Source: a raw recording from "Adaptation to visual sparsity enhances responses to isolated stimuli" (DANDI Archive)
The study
The authors image genetically targeted neurons of the motion-vision pathways in the optic lobe of living, head-fixed Drosophila by two-photon microscopy while the fly views light and dark patterns. They ask how these neurons adapt to stimulus sparsity, that is, whether contrast changes are rare and isolated or dense.

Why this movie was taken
It is one of many recordings across ON- and OFF-pathway cell types, not chosen for what it shows; it may be uneventful. Mi1 neurons (ON-pathway medulla cells) express GCaMP6f (brighter = more calcium) in a female, 2-7 days old (genotype listed as +;UASGC6f;R19F01). One optical plane, 930 nm excitation. Top: fluorescence, background-subtracted. Bottom: change from each pixel's clip median (grey none, white brighter, black dimmer), more smoothed. First minute (0-59.69 s) of a 15 min recording; 195 frames, each averaging 4 raw frames, about 0.31 s apart at the stated 13 frames/s (the file also carries a conflicting 3). Fast changes are blurred. Stimulus identity and times, and scale, are not recorded; the picture may be rotated or mirrored. Speckle is photon noise; paired black and white edges may be tissue motion; faint stripes may be stray stimulus light. No bleaching correction.

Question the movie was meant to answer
Does calcium in Mi1 neurons change during the recording and, if so, where and when?

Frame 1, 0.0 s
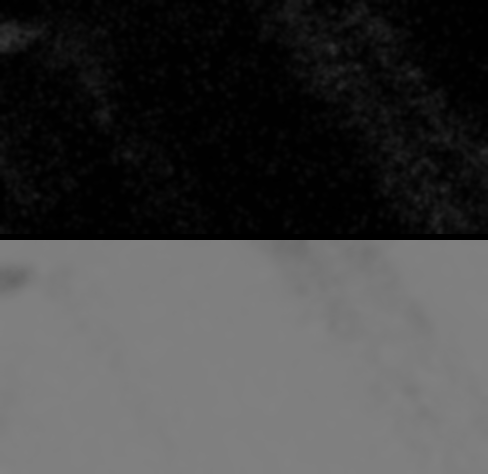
Mi1 neurons are columnar cells, one for each point of the fly's visual field. In other work, each receives input from the lamina neuron L1 in the outer medulla (layers M1 and M5) and sends its axon to M9/M10, where it releases acetylcholine onto T4 motion detectors. L1 depolarises in darkness and inhibits Mi1 through glutamate-gated chloride channels, so a light increment lifts that inhibition, Mi1 depolarises and calcium enters its terminals. GCaMP6f reports that calcium, and the study asks whether the gain of such responses depends on how sparse the contrast changes are.

Here the labelled neurites form a broad, double-stranded diagonal band and, across a nearly empty gap, a fainter arc with one brighter patch at its end. The two are probably arbors in different medulla layers, with the gap crossed by axons too thin or too weakly labelled to show, but the frame alone cannot say which layer is which. Single columns are not resolved.

Calcium starts low: both band and patch are weakly fluorescent and lie slightly below their clip median, the patch most clearly. The neurons therefore seem to be near rest or held down by L1, although a small focus shift could also dim them. One frame cannot show a response.

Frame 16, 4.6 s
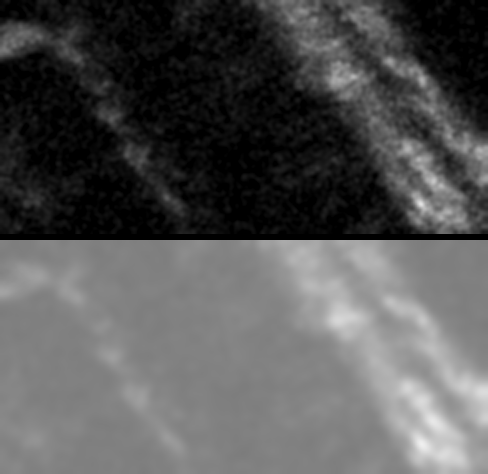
The Mi1 neurons switch from quiet to strongly active, and they do so together. Calcium stays near its starting level through 3.7 s, then by 4.6 s GCaMP6f fluorescence has risen many-fold in both strands of the band and more weakly along the arc. The rise takes under a second and shows no spread from one end to the other, so neighbouring columns were probably driven by a common input rather than by activity passing between them. A widespread light increment, releasing Mi1 from L1 inhibition, would do this, but the stimulus is not recorded.

The neurites keep their positions while the gap stays nearly dark, so tissue motion or stray light alone is a poor explanation. The increase in separate arbors fits calcium entering both dendritic and axonal compartments, though their layers remain unassigned. Beads along the arc may be individual columnar terminals. Uneven gains could reflect local input, expression or depth.

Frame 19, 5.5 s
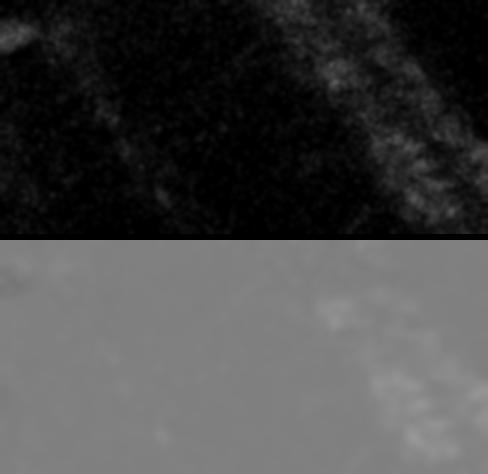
The Mi1 neurons shut the response off almost as quickly as they started it. GCaMP6f fluorescence is still high at 4.9 s, drops steeply by 5.2 s and is close to the clip median by 5.5 s, in band and arc alike. A shared decline suggests that the common drive ended or was cancelled across many columns, probably as L1 inhibition returned and calcium channels closed, leaving pumps and exchangers to clear the calcium. GCaMP6f itself takes several tenths of a second to decay in other neurons, so calcium entry probably stopped soon after the peak. A brief light flash would do this, but so would a transient Mi1 response to light that stayed on.

The band keeps a small excess, mainly where its peak was strongest, so this may be the tail of a larger signal rather than slower local clearance. The arc's end patch dips below its median along one edge, which a slight tissue shift could explain.

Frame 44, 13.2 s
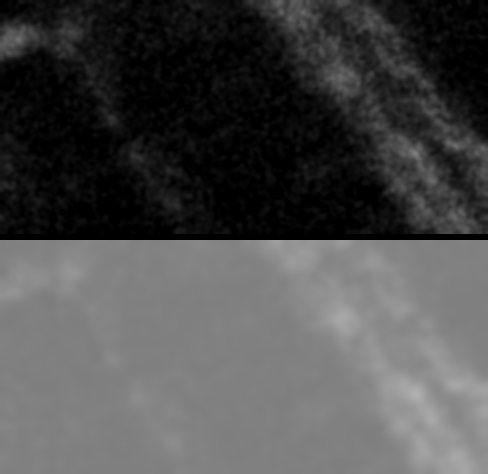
The Mi1 neurons fire in a regular rhythm, one brief shared response about every 2 s, so the first response was not a one-off. GCaMP6f fluorescence peaks near 4.6, 6.6, 8.6, 10.7 and 12.7 s in band and arc alike, each time rising within about half a second and falling with a time constant of about 0.6 s. By 13.2 s the fifth response is already fading.

Such even spacing points to an imposed stimulus rather than an internal fluctuation. In two other Mi1 flies of this dataset calcium pulses on the same schedule, and in a Tm1 (OFF-pathway) fly it follows about half a second later. Repeated brief light flashes, each releasing many columns from L1 inhibition, would explain both. In other work Mi1 holds a plateau while a full-field light stays on (PMC13211874); none is seen here, which also favours short flashes.

Between responses calcium falls most of the way but not quite to rest, reaching about twice the starting level before the next begins. The troughs do not climb, so calcium is cleared each time, and the peaks show no steady decline, so there is no clear loss of gain over these five responses.

At 6.8 s faint threads cross the gap between band and arc, probably Mi1 axons linking the two layers.

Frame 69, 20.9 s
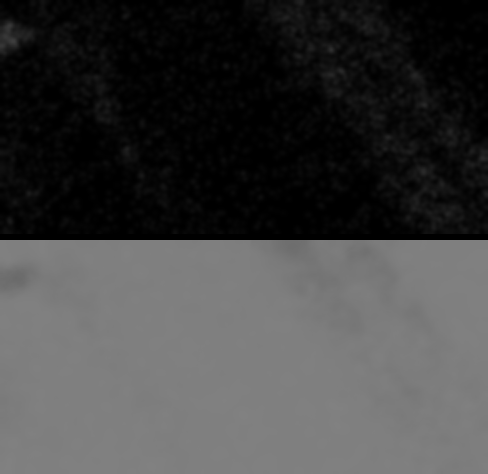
The Mi1 neurons give the last two responses of the rhythmic series and then fall quiet. GCaMP6f fluorescence first finishes falling from the fifth response, reaching a trough at 14.2 s, then peaks near 14.8 s and again near 16.8 s. That makes seven shared responses about 2 s apart, and the last two are as strong as the first ones, so repetition has not visibly weakened them.

The next beat, due near 18.8 s, does not come. Calcium decays to rest by about 19 s and stays there to 20.9 s without any brief event between, so the ON drive has probably stopped and L1 inhibition is in force. The dip below the clip median means only that the median includes active periods, not that calcium fell below rest.

The last response is less uniform than the others: calcium at one end of the band peaks slightly later, at 16.9 s, and reaches about twice the level of the other end. The bright clusters are probably arbors of separate columns, so the drive may have differed locally, but a tissue shift or focus change could also contribute.

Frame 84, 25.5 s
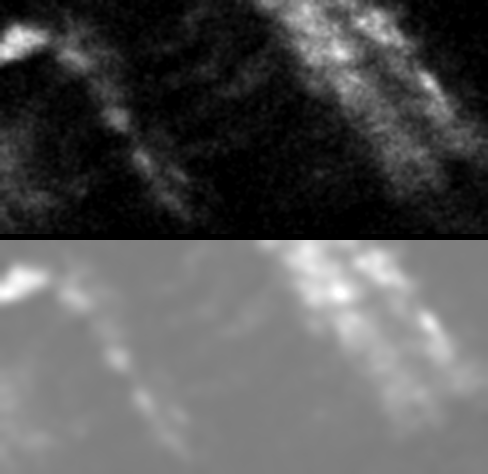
The Mi1 neurons end a lull of about five seconds by switching on in sequence along the band. They stay at rest through 23.7 s. GCaMP6f fluorescence rises faintly at one end of the band at 24.0 s and is high there by 24.6 s, while the remainder is quiet. By 25.5 s calcium is high along most of the band, with the far end still dim.

The arc joins in an order that only partly follows the band. A bead midway along it brightens first, at 24.3-24.6 s; the end patch and nearest beads follow within about 0.3 s, and the farther beads by about 25 s. Threads, probably Mi1 axons, slant across the gap beside the active band end at 24.6 s, so the bead that leads may simply be the one wired to the columns that lead in the band. The end patch lags those columns by about 0.4 s.

Neighbouring columns view neighbouring points in space, so a bright edge sweeping across the visual field would explain the order, though staggered local flashes or lateral spread remain possible. Earlier responses were shared by all visible columns; this event shows that recruitment can also be sequential.

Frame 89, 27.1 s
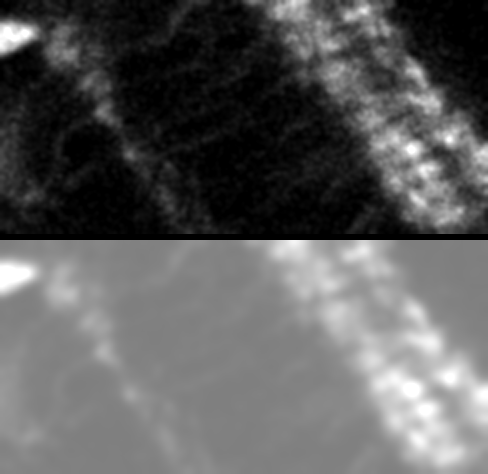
The Mi1 neurons complete the sequential recruitment, with the activation front reaching the last visible columns of the band. At 25.8 s GCaMP6f fluorescence stops at a fairly abrupt border; both strands beyond it light up by 26.5 s and are among the brightest by 27.1 s. Tissue shifts are far too small to explain a dark stretch filling in. The front takes about 2 s to cross the band, steadily enough to fit a moving edge.

The first columns weaken behind it, losing roughly 40% of their peak by 26.8 s, but stay far above rest. Since calcium after the flashes decayed with a time constant of about 0.6 s, entry probably continues at a lower rate, as expected from Mi1's transient-then-sustained response to lasting light in other work (PMC13211874). An edge that leaves light behind it therefore fits better than a narrow bar, though lateral spread remains possible. By 27.1 s these first columns are brightening again, along with the arc's end patch and nearest beads, while the farther beads dim. That suggests a second, local increase in drive.

Clusters in the band, with threads crossing the gap, now probably mark individual columns.

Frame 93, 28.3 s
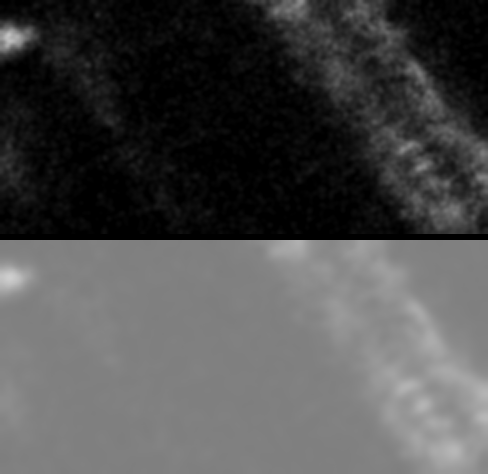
The Mi1 neurons shut down nearly together, although they had switched on in sequence, but only after the first-recruited columns brighten once more. Those columns reach a second GCaMP6f peak at 27.4 s in both strands, at or above their level during the sweep in the endmost ones, while the middle of the band is already fading. Fluorescence then falls along the whole band, and every part loses half its signal between about 27.9 and 28.3 s.

The second rise shows that drive to the first columns was renewed, perhaps by another edge entering the same part of the visual field. In two other Mi1 flies of this dataset a calcium front crosses the arbors at about this time, which supports a visual cause. The near-simultaneous fall suggests that drive then ended across the columns at once, for instance if the field darkened and L1 inhibition returned. The stimulus record would be needed to confirm this.

Most columns clear calcium about as fast as after the brief flashes, and only the first-recruited ones are slower. The arc's beads are nearly gone by 28.3 s while its end patch lingers, so compartments or columns may differ in clearance or in remaining input.

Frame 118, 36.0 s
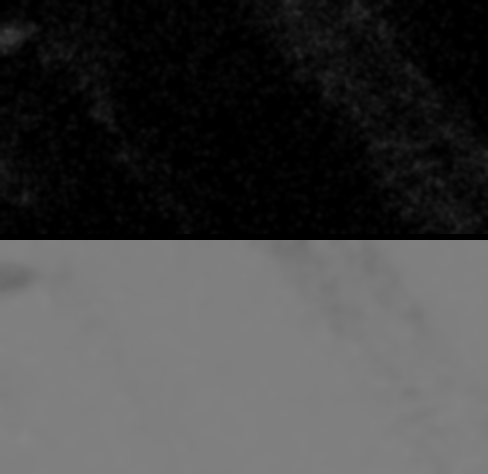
The Mi1 neurons finish clearing calcium and then stay quiet in both arbors, apart from one small local event. The nearest arc beads brighten slightly at 28.6 s, most of the remaining GCaMP6f signal is gone by 29.5 s, and by 30.8 s the band and the arc's end patch are slightly below their clip median, where they largely remain to 36.0 s. This low level matches the earlier lulls, so the long response left no lasting calcium elevation.

L1 inhibition probably holds the columns down with no light increment to relieve it, although a steady field to which Mi1 has adapted would look similar. This is the longest lull so far.

At 34.8 s a small streak brightens between the strands at one end of the band. The local signal roughly triples, holds through 35.1 s and fades by about 35.7 s, much like a brief evoked response, and the tissue does not shift in a way that would produce it. It is probably one or two columns briefly active, either spontaneously or because of a small local light change; nothing else breaks the silence.

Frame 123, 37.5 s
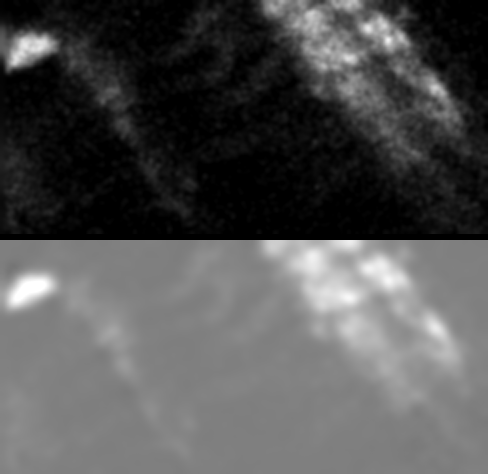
The Mi1 neurons end their lull with a second sequential recruitment that starts at the same end of the band as the one near 24 s. GCaMP6f fluorescence is faint there at 36.6 s, clear but bounded by an abrupt border at 36.9 s, and strong at 37.2 s. By 37.5 s both strands are active well past that border, while the far end is still dim. The first columns stay active behind the front.

The arc's end patch brightens by 36.9 s, followed by its beads and then its farther stretch. At 37.2 s several threads, probably Mi1 axons, stand out beside the active band, which supports the same columns being engaged in both layers.

A repeated start and direction, at roughly similar speed, fits a bright edge crossing the visual field again. Lateral spread from a fixed site is less likely, given the near-simultaneous 4.6 s response, but is not excluded. Tissue shifts again prevent comparing response gain.

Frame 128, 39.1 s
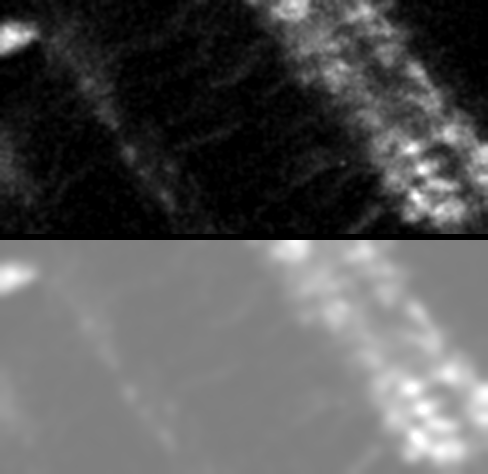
The Mi1 neurons complete the second sweep, with calcium rising in the last visible columns of the band about 1.5 s after the first ones, slightly faster than in the earlier pass. The front moves through the middle of the band by 37.8 s and into the far clusters by 38.5 s, and the final stretch is among the brightest by 39.1 s. The matching direction and similar pace strengthen the case for a repeated moving edge. Threads, probably Mi1 axons, follow a similar order: they stand out near the first columns at 37.8 s and beside the far end by 39.1 s.

Behind the front, the first columns lose up to about 40% of their signal by 38.8 s but remain clearly active, which suggests an initial peak followed by a smaller sustained response, probably to light left behind the edge. Mi1 shows such a peak and plateau to lasting light in other work (PMC13211874). The arc's beads dip over the same interval while its end patch declines only slightly. Because beads and first columns weaken together, this probably reflects the time course of the response in the same columns rather than a difference between layers. By 39.1 s the endmost first columns are starting to rise again.

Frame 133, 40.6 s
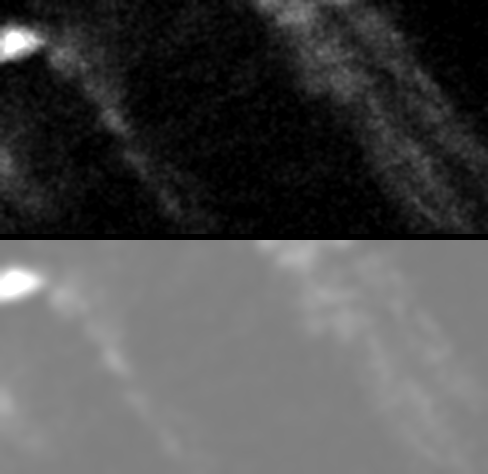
The Mi1 neurons respond a second time in the first-recruited columns and then all switch off almost together. GCaMP6f fluorescence in those columns climbs at 39.4-39.7 s, in both strands, to a level above the sweep itself. The arc's beads and end patch rise with them, while the far columns are already declining. As in the earlier pass, this looks like renewed local drive, perhaps a second edge entering the same part of the visual field; separate arbors in both layers agree, so a tissue shift is a poor explanation. In two other Mi1 flies of this dataset a calcium front also crosses the arbors near 39.5 s.

From 40.0 s calcium falls everywhere. The far columns lose half their signal first, at about 40.0 s, and the first-recruited ones last, at about 40.3-40.5 s, so the excess that remains there at 40.6 s follows from their later, higher peak. So brief a spread favours an imposed stimulus ending, with L1 inhibition probably returning, over columns running down independently in the order of recruitment.

The arc's beads are still visible at 40.6 s as the band fades and the end patch stays strong. The beads' delay fits their own late peak; the patch may be clearing calcium more slowly or still receiving entry.

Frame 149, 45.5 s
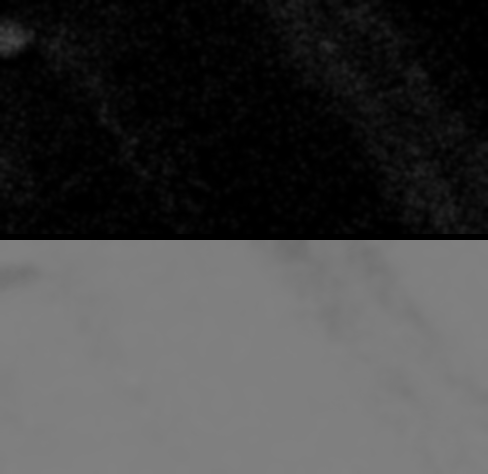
The Mi1 neurons finish clearing calcium after the second sweep, the arc's end patch last. By 41.5 s the middle and far parts of the band are at or near rest, with an excess left only in the first-recruited columns, which clear by about 43 s, and the arc's beads have nearly gone too. The lasting lag therefore belongs mainly to the end patch, not to the whole arc.

That patch fades steadily through 42.2 and 43.1 s and passes below its clip median by 44.0 s, but it is still somewhat above its earlier resting level at 45.5 s. Such a smooth decline looks like calcium removal plus indicator decay rather than a focus jump. It is slower in rate and not just from a higher start: the patch falls with a time constant of about 1.5 s, against about 0.7 s in most of the band. Slower clearance in this compartment, or lingering entry, would explain that.

From 44.0 to 45.5 s the band and beads stay quiet, probably under restored L1 inhibition, though an adapted steady state would look the same. As after the first sweep, the band keeps no lasting elevation.

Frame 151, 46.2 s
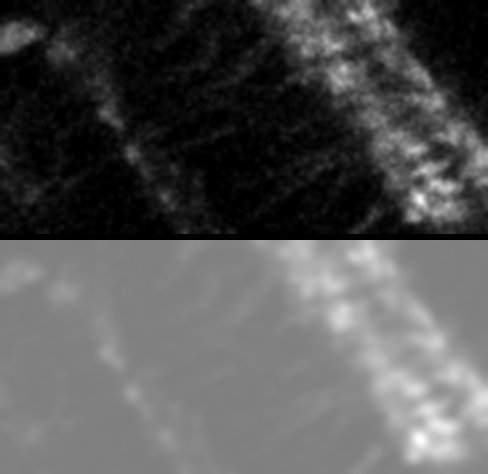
The Mi1 neurons end this lull by switching on all together, unlike in the two sweeps. Band calcium is at rest at 45.5 s; by 45.8 s GCaMP6f fluorescence has risen along the whole visible length of both strands, and by 46.2 s it is high throughout, strongest near the last-recruited end. All parts of the band reach half their rise within about 0.1 s of each other. The peak matches those of the first rhythmic responses, so the ability to respond has been preserved.

The same columns can therefore be recruited in unison or in sequence, so the order probably follows the visual input. This weakens lateral spread from a fixed site. It fits a widespread light increment relieving L1 inhibition everywhere, as near 4.6 s, or an edge that crosses this row of columns side-on. In two other Mi1 flies of this dataset calcium crosses the arbors at about this time as a front, which makes the edge plausible.

The arc's beads rise alongside the band, and threads, probably axons, appear across most of the gap, consistent with many columns being active in both layers. The end patch trails by one or two tenths of a second and reaches the level it had in the rhythmic responses, well below its level in the sweeps.

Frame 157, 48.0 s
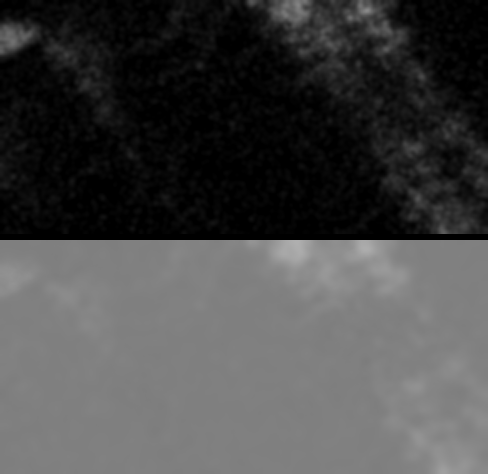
The Mi1 neurons shut off the shared response at different speeds, and the columns that led both sweeps then respond again. From 46.2 s GCaMP6f fluorescence drops fast in those first columns, reaching a trough near 47.1 s almost as quickly as after the brief flashes. The middle and far columns hold on longer, with the far end still well raised at 47.4 s, and then fall by 48.0 s to near the median in the middle and to a modest excess at the far end. Drive therefore probably ended early at one end of the row and later at the other, or faded more slowly there. The arc's beads are near baseline by about 47.4 s, but their weaker signal is lost in noise sooner.

Against this decline, the first-recruited end of both strands brightens from about 47.4 s, more than doubling in the endmost columns by 48.0 s. The end patch and nearest arc beads also rise. Matching changes in separate arbors, with little tissue movement, point to real local drive. The rise stays confined to that end and does not advance along the band by 48.0 s, so it looks like a local stimulus or an edge just entering, rather than a sweep.

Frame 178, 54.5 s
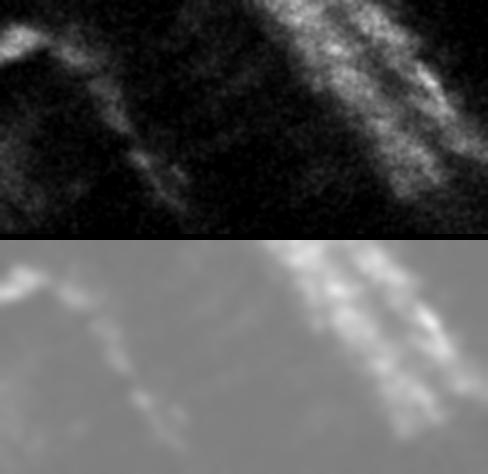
The Mi1 neurons clear the local response, stay quiet for about three seconds, then start another sequential recruitment from the same end of the band. The rise seen at 48.0 s goes no farther: GCaMP6f fluorescence in the first columns fades where it stood, and by 49.2 s both strands are near their clip median. It was a short local response, in both layers, and not the start of a sweep.

The third sweep appears faintly at 53.2 s, and at 53.5 s GCaMP6f fluorescence is high only in the first columns. By 54.5 s it fills most of both strands up to an abrupt border, with the first columns still active behind it. The shared start and direction again favour a bright edge crossing the visual field and relieving L1 inhibition column by column.

The arc is recruited too. Its nearest beads rise by 53.5-53.8 s, while the end patch is still near or below its median at 53.5 s and reaches half its rise only near 54.1 s, well after the first band columns. The patch therefore does not lead.

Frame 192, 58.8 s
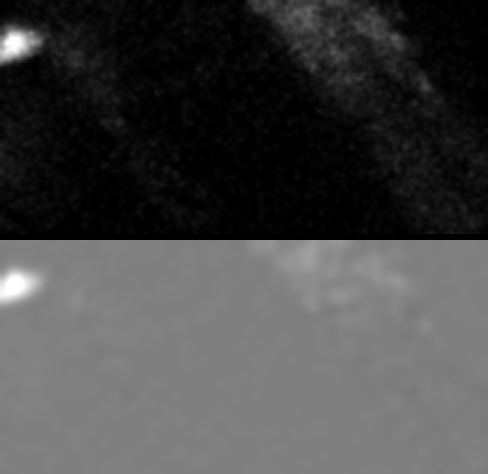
The Mi1 neurons complete the third sweep, quieten in roughly the order they were recruited, and then fire again in the first-recruited columns. The front reaches the far end by about 55.3 s, some 1.8 s after the start, and GCaMP6f fluorescence is highest there at 55.7-56.0 s. The first columns have lost half their signal by about 56.1-56.3 s and the far ones by about 56.8 s, so this shutdown is staggered, unlike those after the first two sweeps.

The first columns brighten abruptly at 57.2 s and by 57.5 s exceed their level in the sweep. The new activity also reaches columns nearly halfway along the band by then, weaker with distance, while the far columns keep fading to their median by 58.2 s. It is fading by 58.8 s. A second rise in the same columns also accompanied the first two sweeps, but there it came before the shared shutdown.

The arc's nearer beads rise too, its farthest ones do not, and its end patch climbs to very high calcium by 57.5 s and remains strong at 58.8 s, so lingering clearance alone cannot explain it. Matching rises in both layers indicate renewed local drive, perhaps a second edge cut short; two other Mi1 flies of this dataset show a calcium front at about 55-57 s.

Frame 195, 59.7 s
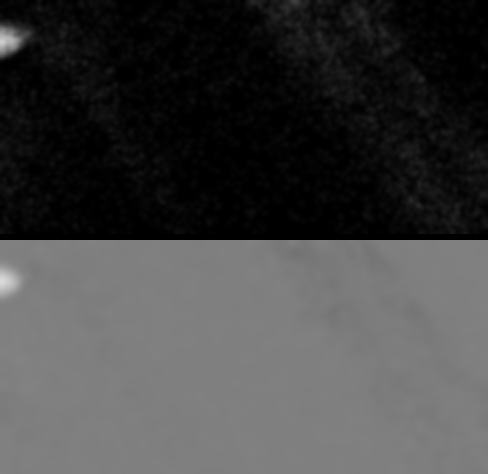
The Mi1 neurons finish the local response in the first-recruited columns and return to rest, with the arc's end patch again lagging. GCaMP6f fluorescence in both strands of the band falls smoothly from 58.8 s, and by 59.7 s it is slightly below its clip median, while the arc's beads have almost gone. L1 inhibition has probably returned, leaving calcium removal and indicator decay to finish the fall.

The end patch fades too but is still strongly raised. Tissue motion moves it partly out of view at 59.1 and 59.7 s, yet it is also dimmer at 59.4 s, when it is back in place, so the decline is real. It falls with a time constant of about 1.5 s, against about 0.5-0.6 s in the first columns. Because the same slow decline followed the second sweep, it looks like a property of this compartment, either slower clearance or longer-lasting input.

Over this minute, Mi1 calcium rose repeatedly in both arbors: seven brief shared responses about 2 s apart, three sweeps, one more shared response and short local responses at the end recruited first, without lasting accumulation in the band. Adaptation to sparsity cannot be judged without stimulus times.

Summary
Mi1 neurons are columnar ON-pathway cells. In other work, a light increment lifts glutamatergic inhibition from L1, so Mi1 depolarises, calcium enters and its axon excites T4. Here GCaMP6f fluorescence rose and fell repeatedly in a double-stranded band and a fainter arc, probably arbors in two medulla layers joined by axons.

The columns first gave seven brief shared responses about 2 s apart, from 4.6 to 16.8 s, with no steady loss of amplitude, and a lull followed. Calcium then swept along the band three times from the same end, at about 24.3-26.4, 36.9-38.5 and 53.4-55.3 s, probably driven by a moving bright edge. With each sweep the first-recruited columns responded a second time, near 27.4, 39.5 and 57.5 s. The first two sweeps ended in a nearly shared shutdown; the third faded in order before the second response. Between the second and third, the columns switched on in unison at 45.8-46.2 s, followed by a local response near 48.0 s. By 59.7 s the band was back near rest, with no lasting calcium elevation, while the arc's end patch remained raised.

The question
Yes: this movie clearly shows that Mi1 calcium changes, and where and when within this plane. Both strands of the band and the arc are quiet at 0.0 and 20.9 s, partly recruited behind a front at 37.5 s, active along their length at 46.2 s and, apart from the end patch, quiet at 59.7 s. Large rises in separate arbors that stay recognisable argue against motion or stray light alone.

The cause is not recorded, but it is very probably visual. Two other Mi1 flies of this dataset follow the same schedule, including the 2 s rhythm, and a Tm1 OFF-pathway fly pulses about half a second later. The movie does not show whether Mi1 adapts to sparsity: the stimulus is unknown, tissue shifts limit gain comparisons at single sites, and frame averaging hides fast dynamics.

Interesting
1. The same columns are recruited in unison or in sequence, always from the same end in the full sweeps. In two other Mi1 flies calcium fronts run in opposite directions at different times, so retinotopic visual drive is far likelier than lateral spread from a fixed site. I am confident. Align to the stimulus record and reverse the edge direction: the front should reverse too.

2. The arc's end patch decays about twice as slowly as the band. It joins every event, including 46.2 s, but reaches much higher levels with the sweeps than with the brief shared responses. It could be a compartment with slower clearance or longer input, or a different cell labelled by the driver. The lag is fairly certain; its cause is not. Label cells sparsely and image a volume with a motion-independent red marker.

3. The first-recruited columns respond again near 27.4, 39.5, 48.0 and 57.5 s while the others fade. Both layers rise, and fronts cross other flies' arbors near the same times, apart from 48.0 s, so a second edge or local stimulus is likely; rebound as inhibition lifts is an alternative. Confidence is moderate to high that the rises are real and moderate on cause. Test with repeated trials, and L1 silencing or GluClα knockdown in Mi1.

